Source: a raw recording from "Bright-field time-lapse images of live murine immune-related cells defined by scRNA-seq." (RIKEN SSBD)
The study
The depositors filmed single live mouse cells in bright field, then isolated each with an automated cell picker and profiled it by single-cell RNA sequencing, which gave its type. One set covers three cell lines (T cell, leukemia, hematopoietic progenitor); the other covers primary CD4+ T, CD8+ T and B cells from blood.

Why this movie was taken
It is one of many single-cell recordings linking label-free images to a sequencing-defined type; it was not chosen for any event. This cell was assigned to the leukemia line; the lines were apparently imaged as a mixture (inferred from the file name). Greyscale transmitted light, Nikon Ti2-E inverted microscope, 20x objective, one focal plane; brightness is optical contrast and depends on focus, not a reporter. 30 frames, 1 min apart, 0 to 29 min. The 32 x 32 µm crop appears re-centred on the cell in each frame (inferred), so travel across the dish cannot be read. Frames were enlarged 4x from 100 x 100 px (0.08 µm per pixel as shown), with fixed contrast. No treatment or stimulus is recorded; medium, temperature and substrate are unknown.

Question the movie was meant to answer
What do the shape, outline and internal texture of this cell look like, and do they change over 29 min?

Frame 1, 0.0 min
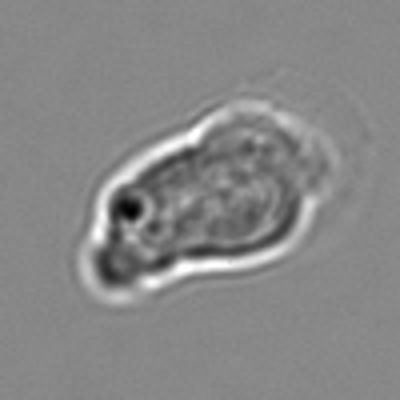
This is a single mouse leukemia-line cell, a transformed blood cell typed afterwards by sequencing. Its outline is set by the actin-myosin cortex beneath the plasma membrane. In motile leukocytes generally, branched actin polymerisation pushes out a thin front while myosin II contraction pulls in the rear and shapes a uropod, and the nucleus fills much of the cell. With no label or recorded stimulus, the recording asks what shape, outline and texture this cell has by itself and whether they hold over 29 minutes. Contrast comes from refraction, so it cannot identify molecules.

The cell is already polarised rather than round, about 24 µm long and 12 µm across its broad part. That broad end extends a thin, faint, ragged-edged sheet, probably a lamellipodium or ruffle, and the opposite end narrows to a rounded knob resembling a uropod. This suggests a front and a rear, but one frame cannot show migration. A curved boundary within the broad part may be the nuclear envelope, around mottled contents. Beside the knob sits a compact, strongly refracting body about 2 µm wide, perhaps a lipid droplet, a vacuole or ingested debris. The continuous outline, without widespread blebbing, gives no clear sign of death.

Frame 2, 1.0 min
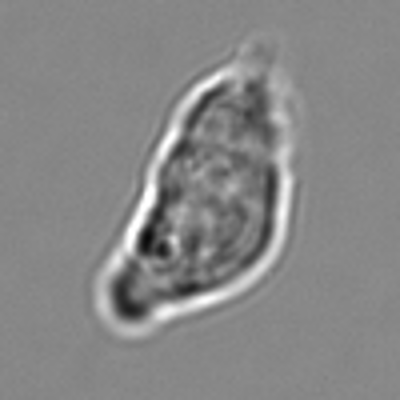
The cell advances toward its front while remodelling it. Within one minute it lengthens from about 24 to 27 µm, narrows slightly, and its long axis swings by roughly 30°. A faint background texture shared by successive frames survives the re-centring, and against it the cell's centre moves about 7 µm toward the new tip while the knob follows by 4-5 µm. If that texture belongs to the camera rather than the dish, stage error would add to these values. The knob therefore trails, which supports the uropod reading. The broad ragged sheet has given way to a tapered end with a faint, blunt protrusion at its tip and a thin ruffled margin along one flank, so actin assembly has probably shifted to one side of the old front and steered the cell. A passive pivot would not reshape the front this way.

The curved boundary remains along the convex flank behind the new tip, consistent with a nucleus that has not entered the protrusion. Near the knob, two smaller refractile bodies now lie where one large and one faint body were; movement or a focus change is as likely as splitting.

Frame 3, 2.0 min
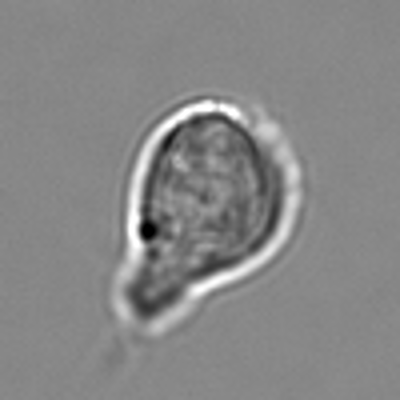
The cell hauls its rear up behind an advanced front and gathers into a compact body on a short stalk. It shortens from about 27 to 20 µm and widens to roughly 13 µm. Against the fixed background the front edge still gains about 3 µm, while the knob moves forward by about 9 µm, so the shortening comes from the rear and not from a collapsing front. Cortical contraction, probably by myosin II, has released the rear and pushed cytoplasm forward, filling the pointed tip out into a smooth dome. A thin, uneven margin persists along the neighbouring flank, suggesting that protrusion continues there.

The knob persists but is blunter, and a faint strand about 4 µm long now trails from it across ground the rear has just left. This is how a retraction fibre should look, membrane left attached as the rear pulls forward, and it strengthens the uropod reading.

A smooth inner contour beside the ruffled flank may be the nuclear envelope, or the edge of the thick cell body beneath a thin lamella. One strongly refracting body remains at the neck with a smaller one beside it, so earlier apparent splitting still cannot be separated from focus.

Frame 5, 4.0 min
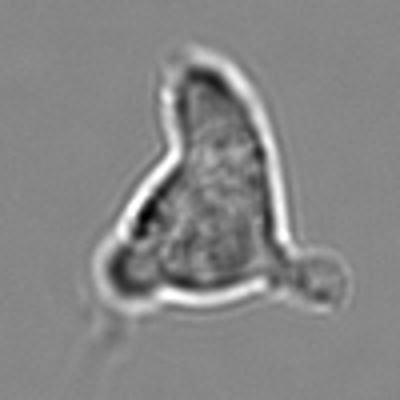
The cell keeps crawling the same way, about 3 µm in each minute, while its protrusive activity moves around the periphery and then splits between competing sites, turning a compact body into a three-cornered one. At 3 min the previously ruffled flank is smooth, while the dome opposite the knob has a ragged margin behind a very faint sheet reaching about 5 µm ahead, probably a lamellipodium. By 4 min a blunt lobe has filled the ground this sheet had covered, as if thick cytoplasm flowed in behind the thin front. A pale, rounded protrusion about 5 µm across has also emerged on a narrow neck from the flank nearest the rear, smooth a minute before.

Its rounded shape and constricted base suggest a pressure-driven bleb, but a thin actin-rich pseudopod fits too, and small granules lie inside it. The concave edges between the corners suggest a cortex under tension, perhaps held at adhesions. The knob and trailing strand follow behind, so the rear remains the steadier landmark. The refractile body, compact at 3 min, now looks elongated and uneven along the indented flank; deformation, separation and focus remain possible.

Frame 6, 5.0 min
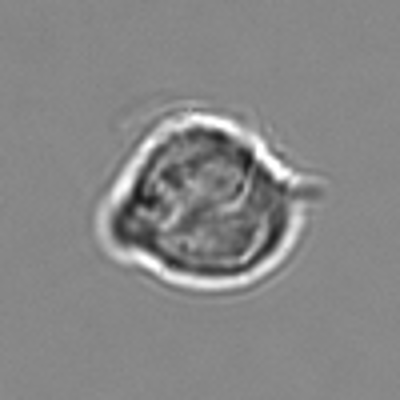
The cell abandons its competing protrusions, reverses and rounds up. It shrinks from about 21 µm in its longest dimension to a compact body roughly 16 by 14 µm, and its centre moves about 13 µm back, nearly opposite to its travel so far, so that it now lies almost wholly behind the ground it held a minute ago. Withdrawal of the long lobe alone cannot explain that, because the knob also moves about 10 µm. The front has probably lost its hold while cortical contraction pulled the cell toward its rear attachments; brief detachment and drift would fit too. Its projected area falls by about a quarter, so the cell has probably thickened upward as it contracted.

The rounded side protrusion has gone. A stub about 3 µm long on the same side may be its remnant or a new projection, so bleb and pseudopod remain unresolved. A very faint, thin margin outside the opposite flank suggests protrusion continues there. The knob is shallower, and its trailing strand is no longer visible, having retracted, detached or left focus.

Sharp curved boundaries now divide the interior into lobes. They may mark an indented nucleus repacked as the cell shortened, or folds of surface membrane. Refractile granules remain clustered near the knob, supporting its continuity as a landmark.

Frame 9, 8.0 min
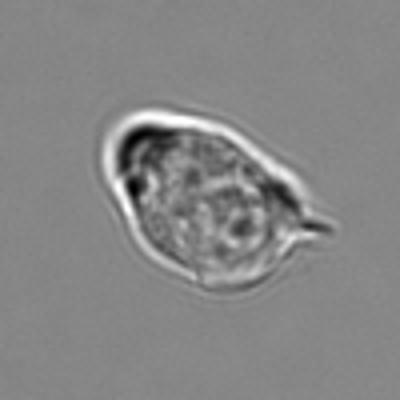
The cell goes through another cycle of extension, collapse and re-extension, each step within about a minute, without gaining ground. By 6 min the stub has grown from 3 to about 6 µm, stretching the cell to roughly 22 µm while the body shifts about 4 µm its way. So it was a growing projection, and its narrow, straight form favours an actin-supported process over a bleb. By 7 min it is gone, the body is about 15 µm across, and the cell has moved 8-9 µm away from where the process pointed, so the process probably failed to hold and contraction drew the cell back. The adjoining flank is now ragged and fingered, probably ruffles from actin assembly spread over a broader front. By 8 min that flank is smooth and the cell is teardrop-shaped, about 20 µm long including a new 3 µm spike; thin protrusion or retraction fibre both fit.

A faint strand beyond the knob at 6 min suggests it had left focus at 5 min, unless it is new. The knob then broadens into a dome, but a dense granule stays nearby, so the rear probably persists. The sharp inner boundaries have not lasted, favouring transient folds over fixed nuclear lobes. A ring with a dark centre could be a nucleolus or vacuole.

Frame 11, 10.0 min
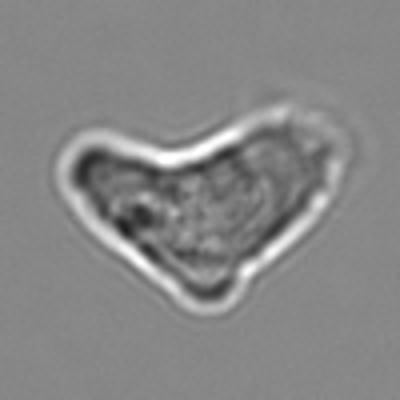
The cell builds a broad front, then switches it to another side within a minute and follows it. At 9 min a very faint sheet reaches about 3 µm beyond the ragged margin opposite the rear, probably a lamellipodium, and the cell creeps 2-3 µm that way. The spike persists at that margin's corner but has swung to point almost parallel to the sheet's advance, so it may be a filopodium or fold bordering the front.

By 10 min the spike is gone. A smooth, blunt lobe lies roughly where the sheet was, while a new lobe with a faint ruffled edge extends to one side. The cell's centre shifts about 6 µm toward this new lobe with the knob trailing 4-5 µm behind it, so the side lobe has become the working front. The cell now spans about 23 µm, and the formerly convex flank is indented between new front and rear, consistent with cortical tension between two lobes.

The rear narrows into a knob again with the dense granule beside it, supporting a lasting rear. A curved contour, probably the nuclear edge, stays behind the new front. The dark-centred ring is no longer recognisable, weakening a stable nucleolus, though focus may hide it.

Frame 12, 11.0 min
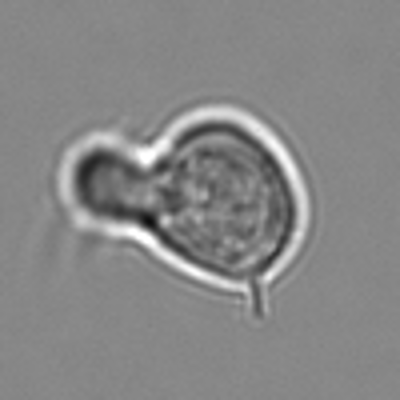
The cell stops advancing and draws in both leading lobes within a minute, gathering into a rounded body about 13 µm across joined by a neck to the rear lobe, now about 7 µm wide. Its centre moves only about 1 µm. The lobe tips withdraw by a few micrometres and the hollow flank between front and rear fills out, so cortical contraction has probably redistributed cytoplasm in place, some of it perhaps into the rear lobe. The body's edge is now smooth where it was ruffled, so protrusion there has stopped for now. A straight 3 µm spike stands near where the blunt lobe joined the ruffled flank. It is probably a retraction fibre or collapsed membrane fold, though a filopodium fits too.

The rear lobe covers the same ground as the earlier knob and has not pushed outward, so it is probably that knob, and a polarity reversal is unlikely. It looks smooth inside, dark granules lie at its neck, and faint streaks beside its edge are probably trailing fibres. A curved contour runs just inside the rounded body's far edge, consistent with a large nucleus filling most of it and staying out of the narrow lobe.

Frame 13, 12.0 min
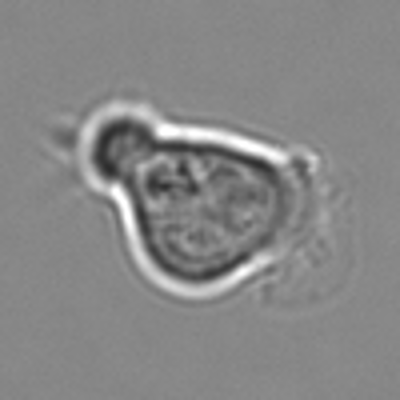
The cell turns, spreading a broad thin sheet on one side opposite a tightened rear. A very faint, wrinkled sheet now reaches about 5-6 µm beyond the thick body, along a margin that was smooth a minute ago. Its breadth and thinness suggest a lamellipodium driven by branched actin assembly; a bleb would usually be smoother and rounder. The bright outline fades where the sheet joins the body, as expected where the cell thins. Meanwhile the thick body has shifted about 6 µm, largely sideways to its old axis, so part of the sheet lies over ground the body has just left and only its far corner, about 4 µm, reaches new ground. Some of it may therefore be thin membrane left behind as the body withdrew. The straight spike is gone, and a small dense nub at one corner of the sheet may be a ruffle or folded membrane.

The rear lobe has contracted into a rounder knob about 5-6 µm across, so some cytoplasm probably moved back into the body. Faint streaks trail from the knob directly away from the sheet, favouring a uropod with retraction fibres. Dark granules gather in the body just ahead of the knob, while curved inner contours suggest the nucleus stays out of the sheet.

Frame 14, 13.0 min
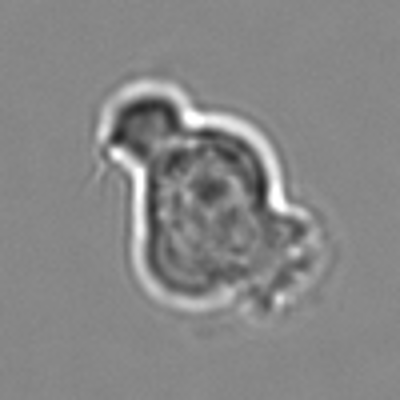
The cell advances about 5 µm while keeping its front on the same side and converting the thin sheet into a thicker, ruffled lobe. The smooth, faint margin has become a ragged one with coarse dark and bright folds, about 9 µm across and reaching 4-5 µm beyond the body. Actin-driven membrane has probably lifted and folded back because the sheet adhered weakly; cytoplasm entering it as the body moves up could also thicken it. Either way, this front is remodelled and not abruptly withdrawn. Its coarse, irregular texture argues against a single smooth bleb, and a sharp notch at its base suggests that the neighbouring cortex is under tension.

The rear knob follows by about 3 µm, blunter and angular, and the knob-to-front axis has swung by about 20°. Fine fibres about 2 µm long now leave one corner of the knob sideways, so that corner may still be tethered while the cell turns.

The dark granule cluster ahead of the knob has dispersed or left focus. A dark patch about 2.5 µm wide now lies deeper in the body; regrouped granules and a nucleolus both fit.

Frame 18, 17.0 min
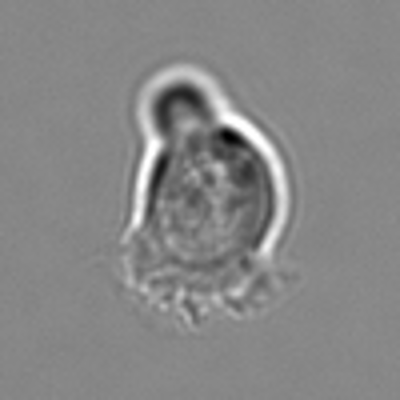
The cell gains about 9 µm in four minutes, its rear trailing, while it redirects its front through another cycle of broad front, narrowing, re-spreading and ruffling. At 14 min it has ruffled edges at two corners, with a very faint sheet between them. By 15 min it has drawn into a spindle about 23 µm long. By 16 min, with the body almost stationary, a new sheet, probably a lamellipodium, fans 8-9 µm out from the flank that was smooth a minute before. By 17 min the body has moved 4-5 µm, partly onto the ground this sheet had covered, and the front is a coarse, folded margin about 14 µm broad opposite the knob. As at 12-13 min, a thin sheet gives way to ruffles within a minute, probably as membrane lifts and folds back or as thick cytoplasm enters from behind.

A bright-rimmed vesicle 2-3 µm wide appears near the spindle's ruffled tip, lies at the body edge at 16 min and is not seen at 17 min. It may be a macropinosome formed by closing ruffles, though a membrane fold fits.

The knob persists throughout, strengthening the uropod reading. Granules gather between it and a rounded contour, probably the nucleus, which stays behind the front.

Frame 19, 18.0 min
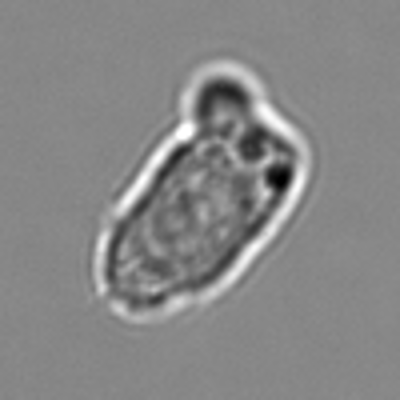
The cell gathers its broad, folded front into a narrower, blunt lobe while keeping its rear. Within a minute, the ruffled margin shrinks from about 14 µm to 8-9 µm wide and becomes mostly smooth. Overall length stays near 21 µm, so the body reshapes into a tapered cylinder instead of collapsing as it did at 11 min. Ruffling actin has probably disassembled while the lateral cortex tightened, and cytoplasm may have filled the space behind. Small notches at the tip and streaks just inside could be leftover folds, and no thin sheet is clear now.

The knob persists, but the axis to the front has swung about 25-30°, leaving a shoulder beside the knob. Two dark bodies, each about 2 µm across, now stand out there. They were probably the blurrier dark patches nearby at 17 min, sharpened by focus, and could be vacuoles or dense granules. The large mottled interior looks more elongated, which would fit a deformable nucleus squeezed along the body, though its boundary is unclear.

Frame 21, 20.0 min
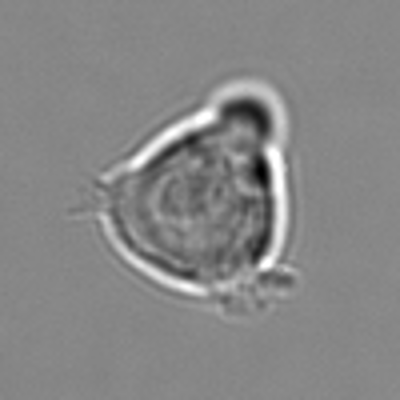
The cell lunges forward with its rear in tow, then divides protrusion between two corners and slows. At 19 min the whole cell has moved about 9 µm, the knob as far as the front, and a very faint sheet, probably a lamellipodium, reaches about 3 µm beyond a ragged margin on the formerly smooth flank. Front extension and rear retraction therefore stay coupled here. By 20 min the cell has gained only about 2 µm more, and the sheet has shrunk into a folded tuft about 6-7 µm wide, again suggesting that a weakly attached sheet lifts and folds back within a minute.

A second corner now opens on the opposite flank, where the outline fades and fine fibres extend about 3 µm. These could be filopodia on a new, thin front, or retraction fibres holding a tethered corner. The smooth, taut edges between corners fit cortical tension, as the cell shortens from about 21 to 18 µm.

The knob persists but is shallower. One dark body stays beside its neck; the other has merged, moved or left focus. Curved inner contours look rounder than at 18 min, consistent with a nucleus relaxing after being squeezed.

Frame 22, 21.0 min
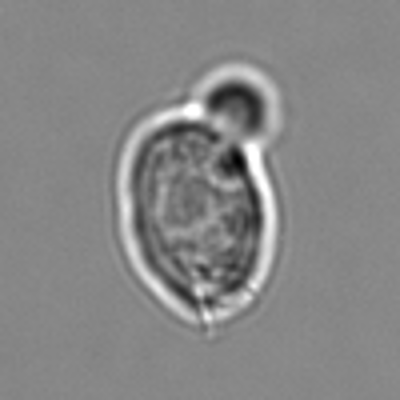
The cell withdraws both competing corners within a minute and gathers behind a nearly smooth outline, while still creeping about 2 µm away from its rear. The folded tuft and the fibre-bearing corner are gone, leaving an oval body about 12-13 µm wide. Cortical contraction has probably overcome actin-driven extension at both sites and squeezed the body forward between them. The fibres vanished with their corner, so filopodia and retraction fibres remain equally possible. At the pole opposite the knob, a thin spike reaches 1-2 µm out and continues as a line across the cell edge, probably a collapsed fold of the old front or a remaining fibre.

Total length rises from about 18-19 to 20-21 µm because this pole advances nearly 3 µm, while the knob's outer edge moves up by only about 1 µm. The knob looks more prominent probably because the neighbouring corner has been drawn in, with no sign of it being pushed outward. Its outline is blurrier than the body's, suggesting it sits at another height, as uropods in other leukocytes often lift off the substrate. The dark body stays at the neck, probably an organelle or vacuole held in the rear.

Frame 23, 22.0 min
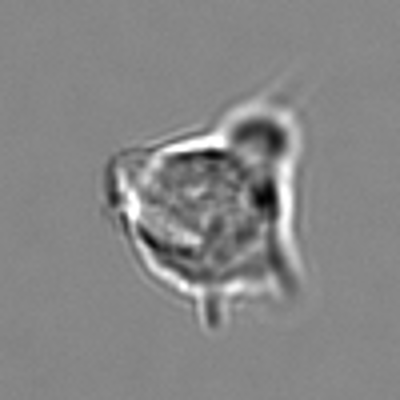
The cell turns its effort sideways, opening a protrusion on one flank while pulling back its old front pole. The smooth oval has become an angular body whose centre shifts only about 2 µm, toward that flank. There the outline gives way to a very faint sheet with a dense edge reaching about 3 µm onto new ground, probably a lamellipodium starting to fold. A second corner comes to a point on the other side, but its tip lies about where the flank already was, so it is probably an attached tip left as the neighbouring edge drew in, with a faint margin around it. The nearly straight edges toward the knob suggest cortical tension.

Between these corners, the body edge at the old front pole has withdrawn by about 3 µm. The spike there is now about 3 µm long and thicker, yet its tip has moved back too, so it is not simply a fixed attachment exposed by withdrawal; a refolded membrane or a new process fits.

The knob is shallower, and faint fibres about 4 µm long trail outward from it, again supporting a uropod with retraction fibres, although focus may have hidden them at 21 min. The dark body remains near its base.

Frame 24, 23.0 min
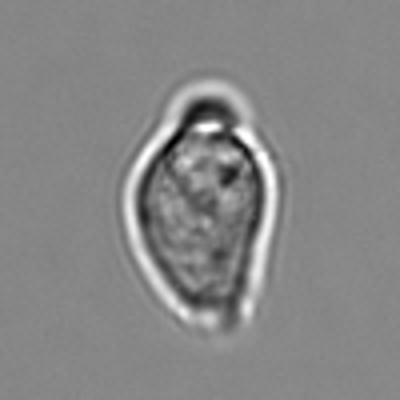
The cell resolves the competition between its two corners in favour of one axis and surges along it, becoming a smooth teardrop about 20 µm long and 11-12 µm wide. Its centre moves about 10-11 µm in the minute, and its tapered end lies about 11 µm beyond the pointed corner of a minute ago, so that side has probably become the front and cytoplasm has flowed into it. The folded sheet and the spike have gone, withdrawn as cortical tension drew in both flanks. The outline weakens at the advancing tip, with a faint margin only 1-2 µm beyond it, so the cell is moving fast without a broad lamellipodium; contraction from the rear may supply much of the push.

The knob has come forward about 7 µm and is again a rounded cap about 5 µm across, set off by a bright band at its neck, which fits a constricted uropod. Its fibres are no longer visible, through release or a focus change. The dark body still lies a few micrometres ahead of the knob, supporting its link to the rear. Mottled contents fill the body, but no nuclear boundary is clear.

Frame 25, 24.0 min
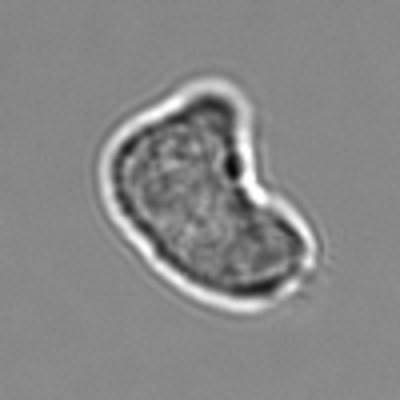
The cell travels about 17 µm in this minute, close to a full body length, and bends its front as it goes. The knob moves just as far and now lies within about 5 µm of where the tip was, so front and rear advance together, one of the fastest steps so far. The straight teardrop has become a kidney shape: the knob-to-front axis swings about 25-30°, and the tapered tip becomes a blunt lobe about 9 µm broad on the side that was nearly straight a minute ago. That flank is now sharply indented between lobe and knob while the opposite one bulges. Cortical contraction on the inner side, with cytoplasm pushed into the lobe, would produce this, as could a front steering sideways ahead of a following rear. The lobe is mostly smooth; only its tip has a broken outline with faint streaks 1-2 µm beyond, so this advance again needs no broad sheet.

The knob is broader and shallower, and the bright neck band has gone, suggesting the constriction relaxed. The dark body keeps roughly its distance from the knob as the flank folds in against it, strengthening its link to the rear. A faint contour follows the convex flank, but the nuclear boundary remains uncertain.

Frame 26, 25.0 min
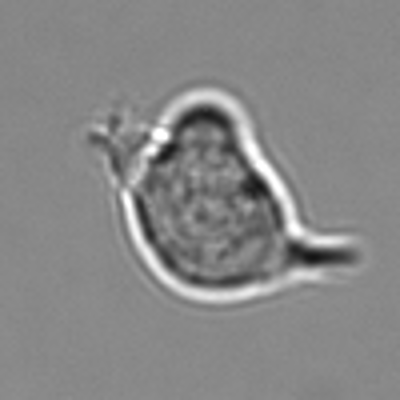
The cell keeps moving away from its knob, about 9 µm in the minute, and sends a narrow process out ahead of its flank. The body is rounded again, about 14 µm wide, with the indented flank erased, and its front edge lies about 6 µm beyond that of a minute ago. The straight process is about 6 µm long, and its tip stands about 10 µm past the old lobe's tip on ground the cell had not covered. So it is probably an actin-supported pseudopod and not a tether left by a collapsed lobe.

Beside the knob, a faint, forked and folded membrane reaches 4-5 µm out from a weakened, beaded edge. It lies over ground the thick body occupied a minute earlier, so it is more likely membrane still attached behind the moving body than a new lamellipodium, although late ruffling there is possible. The knob has come forward by about 9 µm and remains at the trailing side, so it still marks the rear.

The dark body remains on its flank, blurrier. Curved inner contours around a small dark spot fit a rounded nucleus with a nucleolus, although diffraction could produce such rings.

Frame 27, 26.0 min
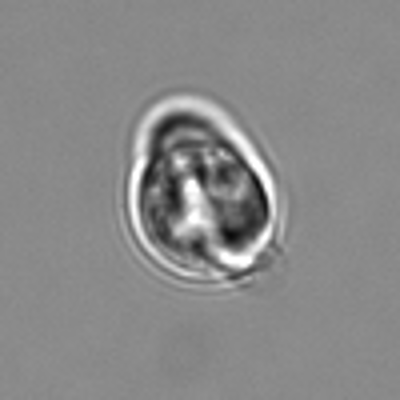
The cell draws itself up to its leading process and contracts into a compact egg, about 15 by 12 µm. Its centre moves about 10 µm toward the process, so the body now sits where the process tip was; the process probably held while contraction or flow brought the body to it. The knob comes forward about as far, and the forked membrane beside it is gone, probably released from the ground as the rear left. The projected area falls by nearly a third, so the cell has probably thickened upward, with volume loss less likely.

A strongly refracting, branched streak now runs through the body between darker lobes. It may be a deep surface fold or nuclear cleft formed as the cell compacted, though a thicker cell or a focus change would also sharpen it. The rings around a dark spot have not lasted, weakening the nucleolus reading.

On the side away from the knob, a faint sheet with a thin dark edge extends 2-3 µm beyond the body, several micrometres past the old process tip, and is probably a small new lamellipodium. The knob persists as a broad dome at the trailing side. The dark body on its flank can no longer be identified with confidence.

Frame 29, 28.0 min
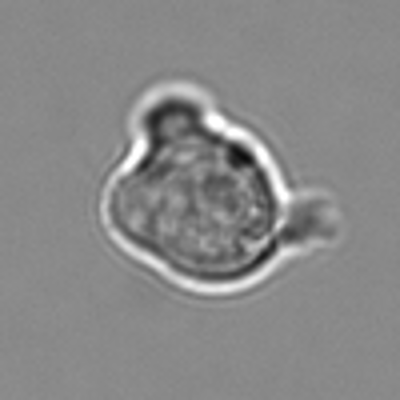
The cell slows and spreads again from its compact egg, its knob still behind. At 27 min it has moved about 5 µm farther; the body is rounder, and a tapered spike about 4-5 µm long juts from the leading side. A second thin dark line crosses the cell edge about 6 µm away, with a flattened margin between them. These are probably folds or fibres at attached points, with taut cortex between them.

By 28 min both are gone and the cell has moved less than 2 µm more. A blurred, rounded lobe about 4-5 µm across bulges from the flank near the spike's base, while a smooth blunt lobe swells on the opposite flank. The blurred lobe could be a bleb or a thick pseudopod raised above the focal plane. The projected area has regained about 30% since 26 min and the body is more evenly granular, supporting earlier upward thickening, now reversed. Competing lobes with little travel fit a front that has not been settled.

The knob becomes a distinct cap with a pinched neck, consistent with a uropod. The bright internal streak is gone by 27 min, favouring a transient fold or optical effect over a stable nuclear cleft. A dark body about 2 µm wide lies again near the knob, probably the earlier one.

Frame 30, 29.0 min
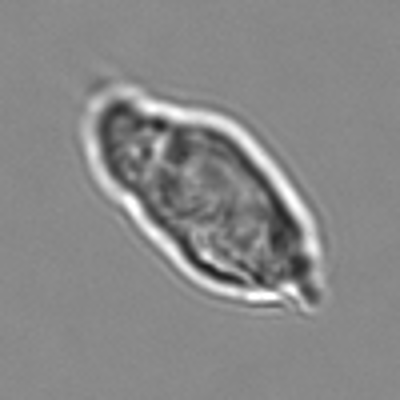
The cell ends the recording by committing to one axis and lunging along it, its centre moving about 17 µm in the last minute. It stretches from a broad body into a spindle about 23 µm long and 10 µm wide, and its rear end now lies about where the blurred lobe was, so the cell has passed through that site in the direction the lobe pointed. The lobe was probably the new front. Cortical tension along both flanks probably squeezed cytoplasm lengthwise. The tapered leading tip bears only a stub about 2 µm long and no broad sheet, so this advance, like that at 24 min, does not depend on a visible lamellipodium.

The knob has probably widened into the blunt trailing end, with faint streaks just beyond resembling retraction fibres. Small granules fill this end, behind a larger mottled region that may be the elongated nucleus; the earlier dark body cannot be matched with confidence. A bright line near the tip may be a surface fold.

Over 29 minutes the cell's shape and texture change from minute to minute while it migrates about 95 µm from its starting point, with a knob as its most durable landmark, trailing during most of the travel.

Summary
This leukemia-line cell crawls, through repeated cycles of protrusion and contraction, ahead of a more durable rear knob. Actin assembly probably pushes out thin sheets and lobes, while cortical contraction, presumably by myosin II, draws the rear up and redistributes cytoplasm. Re-centring hides travel, but a faint background pattern common to the frames restores it: the cell ends about 95 µm from its start. It first moves about 21 µm toward its front (0–4 min), hauling in its rear at 2 min. At 4 min protrusions compete, and at 5 min the cell rounds up and jumps about 13 µm back. It then works slowly the other way, averaging 4 µm/min with many turns (5–22 min). Broad sheets, probably lamellipodia, appear at 12 and 16 min and give way to coarse ruffles at 13 and 17 min; the cell nearly stalls at 20–22 min while corners open and close. From 22 min, with a single axis restored at 23 min, it averages about 10 µm/min, including steps of about 17 µm at 24 and 29 min. It compacts at 26 min, respreads at 28 min and ends as an advancing spindle about 23 µm long.

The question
The movie answers the question clearly for shape and outline, and partly for internal texture. The shape is polarised but unstable, changing every minute among elongated (0–1 min), compact (5, 26 min), teardrop (8, 23 min), ruffled-front (17 min) and spindle (29 min) forms. Projected area falls by about a quarter at 5 min and nearly a third at 26 min, then recovers, which suggests upward thickening. The outline is smooth where protrusion is quiet and ragged or faint at sheets and ruffles, yet the fastest travel has a mostly smooth outline. The interior stays mottled and granular throughout, but its folds, rings and contours come and go (5–8, 25–27 min), and a single focal plane cannot separate rearrangement from defocus. The nucleus is never firmly identified. Travel assumes the background belongs to the dish; if it belongs to the camera, stage error would add.

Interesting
1. The cell moves away from its knob in about four of five one-minute steps, and the knob often carries trailing fibres (2, 12, 22 min), so it behaves as a uropod. Confidence is good after 12 min and moderate earlier, because at 5 min the cell moves back past its former rear. Three other leukemia-line cells ended only about 12, 21 and 42 µm from their starts, so this cell may be unusually motile. Image myosin IIA and ezrin, and record a wide field without re-centring.

2. Broad sheets accompany slow travel (12–17 min), while the fastest steps (24, 29 min) show little or no sheet. The cell may switch from lamellipodial crawling to contraction-driven amoeboid movement, perhaps where adhesion is weak. The pattern is visible, but the cause is a guess, and one frame per minute may miss short-lived sheets. Compare ICAM-1-coated and uncoated surfaces with labelled actin and a myosin inhibitor, at seconds per frame. A bright-rimmed vesicle near ruffles at 15–16 min might be a macropinosome; fluorescent dextran would test it.

3. A dense body often lies near the knob (0, 8, 23 min), possibly a lipid droplet or lysosome held in the rear. Lysosomes gather at the uropod of migrating dendritic cells and support myosin II contraction there (PMC8184920), and endocytic vesicles do so in a leukemic B-cell line (PMC9763939). Its continuity here is uncertain. Use BODIPY, LysoTracker and rapid z-stacks.

